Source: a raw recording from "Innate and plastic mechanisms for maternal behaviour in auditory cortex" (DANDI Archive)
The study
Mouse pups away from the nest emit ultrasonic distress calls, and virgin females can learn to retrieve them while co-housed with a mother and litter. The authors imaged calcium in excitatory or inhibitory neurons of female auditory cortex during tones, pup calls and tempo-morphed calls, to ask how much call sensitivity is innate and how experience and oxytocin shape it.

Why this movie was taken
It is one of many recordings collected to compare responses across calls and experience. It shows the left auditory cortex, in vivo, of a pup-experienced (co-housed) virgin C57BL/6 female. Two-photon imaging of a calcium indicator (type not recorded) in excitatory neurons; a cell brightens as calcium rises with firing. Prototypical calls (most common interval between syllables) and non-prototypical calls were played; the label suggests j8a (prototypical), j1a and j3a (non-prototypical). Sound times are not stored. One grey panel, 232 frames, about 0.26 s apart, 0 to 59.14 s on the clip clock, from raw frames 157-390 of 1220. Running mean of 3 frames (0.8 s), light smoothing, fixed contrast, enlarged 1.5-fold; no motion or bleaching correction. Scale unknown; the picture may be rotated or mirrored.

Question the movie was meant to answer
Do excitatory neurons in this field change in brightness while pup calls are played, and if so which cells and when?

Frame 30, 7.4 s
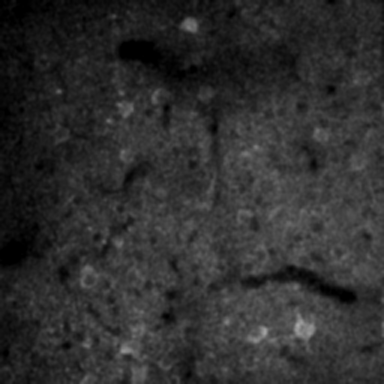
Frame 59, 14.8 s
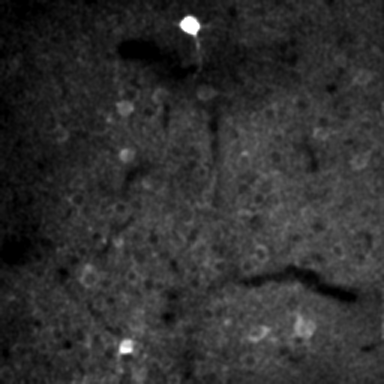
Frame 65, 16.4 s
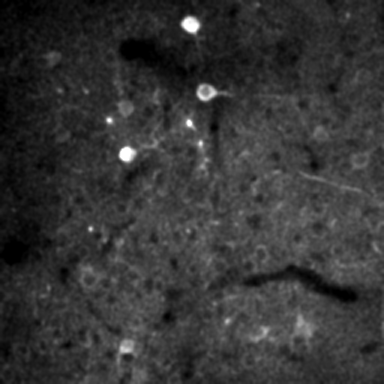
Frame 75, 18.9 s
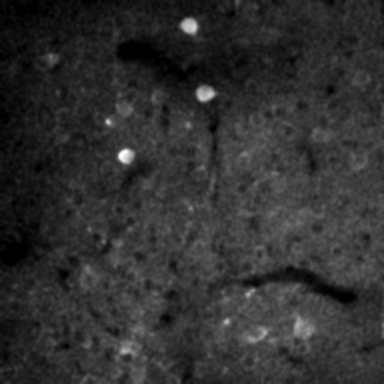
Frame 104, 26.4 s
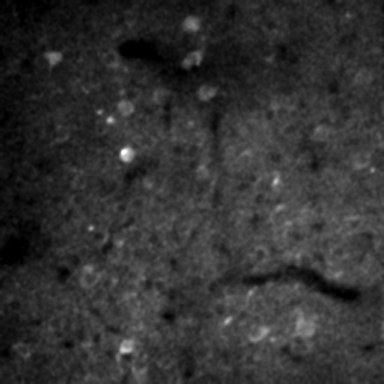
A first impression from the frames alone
One micron-scale hotspot flashes again and again, usually without the soma beside it. Seen: after allowing for slight field drift, a bright punctum appears at what looks like the same place near 6.1-6.7, 8.4, 35.3 (weak), 40.5, 43.8 and 58.1-59.1 s, with a weaker signal at 29.7 s. The adjacent capped soma stays faint at 6.7 and 40.5 s. A neurite leaves that soma in roughly this direction at 50.7 s. Established: dendrites can show local calcium events without somatic spikes, and axonal boutons can look like points. Inference: this may be a dendritic segment of the capped neuron with local events, or a crossing process of a frequently active neuron. The notes report the flashes singly and do not link them.

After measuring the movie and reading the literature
A flashing spot probably belongs to another neuron
A tiny spot in the mouse auditory cortex flashes again and again while the cell body beside it stays dark, but in all seven of its strong flashes across two recordings a second, branched fibre nearby flashed too, so it is most likely part of a neuron whose cell body is out of view.

What could not be tested comes first. No z-stack exists, so the fibre joining the two structures below was never traced, the parent soma was not found, and axon cannot be told from dendrite. Sound times are missing, so nothing can be said about calls. The source paper could not be opened.

In a dense field of excitatory neurons, one small spot flashes strongly six times in 59 s, always within about a pixel of the same place (z 5.4-17.2). Five of the six fall in stable frames. Two weaker peaks, at 29.7 and 52.2 s, fall in poorer focus. The first reader was right to link the flashes.

Whose spot is it? The reader offered a dendrite of the adjacent capped neuron with local events, or a passing process. The second is better supported. A branched process about 27 pixels away rises in 6 of 6 strong flashes here and in the 1 strong flash of rec_15980563, the same field recorded again. It is the best distant partner in the field (r 0.89; null maximum 0.69). The capped soma has four events over the two recordings and the spot is silent at the peak of all four. A second nearby soma, whose neurite points at the branched process, coincides with the spot in 1 of its 5 events. The likely parent is therefore out of view. That is inference.

Several measurements go the other way. In the four weak flashes the process does not clearly follow (z 1.3-3.1), though noise would hide a proportional response. Outside strong events the correlation drops to 0.25 here and 0.16 in the second recording, which rests on a single event. The weak 52.2 s peak falls while the capped soma is still bright and the focus is shifted. The amplitude ratio varies about two-fold or more. The second soma is slightly positive in the event average (z 1.3). My box on another neurite of the capped soma caught no signal, so a positive control is missing. Two fibres sharing input remain possible.

Could processing have made this? There is no projection. The 3-frame running mean spreads each event over about 0.8 s, so 'simultaneous' means within that window; it cannot fix a position, and the shift nulls keep the same smoothing. Clipping flattens two peaks. The clip shows 232 of 1220 frames, so rarer events may be missed.

This is ordinary. Branches of one neuron share most transients (r 0.92, about 3% branch-specific; PMC6974354), and isolated branch events are rare (PMC6821494). Similar spots occur in four of five other movies, 43 of 60 with a partner above its own null. A bright spot should not be assigned to the nearest soma by proximity.

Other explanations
(1) Local event in a dendrite of the capped soma: about 5%. For: its neurite runs near the spot at 50.2-51.2 s; the weak 52.2 s peak. Against: 0 of 4 soma events light the spot at their peak, and a distant branch joins 7 of 7 strong events. Caveats: only the soma's cap is in plane at rest in the main movie, and silence during soma firing does not by itself forbid dendrite-only events. A positive control failed: my box on another neurite of this soma, in rec_15980563, caught no signal. (2) Process of the soma at (260,120): about 6%. For: active with the spot in 1 of 5 of its events (58 s), neurite aimed at the branched process, slightly positive average at four earlier spot events (1.36, 2.4, 3.51, 0.06; z 1.3, percentile 88). Against: spot silent in 4 of 4 of its peaks in rec_15980563 (two of them coincide with capped-soma events). (3) Two cells or axons sharing input: about 8%. Not excluded; two fibres seen together only in strong events would look the same. (4) Drift, focus or noise: below 1%; 5 of 6 strong main events fall in stable frames (q 0.89-0.90).

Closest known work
Nearest: PMC6974354 (opened, passages read): tuft branches of one layer 5 neuron correlate at mean r 0.92, with about 3% of transients branch-specific. Same: separate in-plane pieces flash together. Differs: cell identity was proven by sparse labelling and z-stacks, in visual cortex. PMC6821494 (opened, passages read): most dendritic transients are global and isolated branch events are rare; soma or trunk was recorded too. PMC6664352 (review, opened, passages read): boutons exceed flanking axon and differ more than 10-fold along one axon, which fits unequal amplitudes. PMC5823956 (not opened, search opening only): out-of-focus cells contaminate regions of interest. Left as new: nothing beyond this one instance.

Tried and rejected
Capped soma as parent (0 of 4 soma events). Soma at (260,120) as parent (1 of 5 events; event average z 1.3). Co-active soma in the main field (none). In rec_15980563 other sources reach r 0.73 with the spot (for example (59,259) and soma-like (86,344)), mostly through the single 9.7 s event; most do not recur in the main movie, but (58,257) also has a weak average there (z 5.9) and is not in the consistency map. A first random-time null for that map was contaminated by spot events (maximum 14.8); a clean rerun gave a maximum of 3.8, but from only 5 usable times. The focus-similarity matrix could not separate focus well. Link to calls untestable: sound times are not stored.

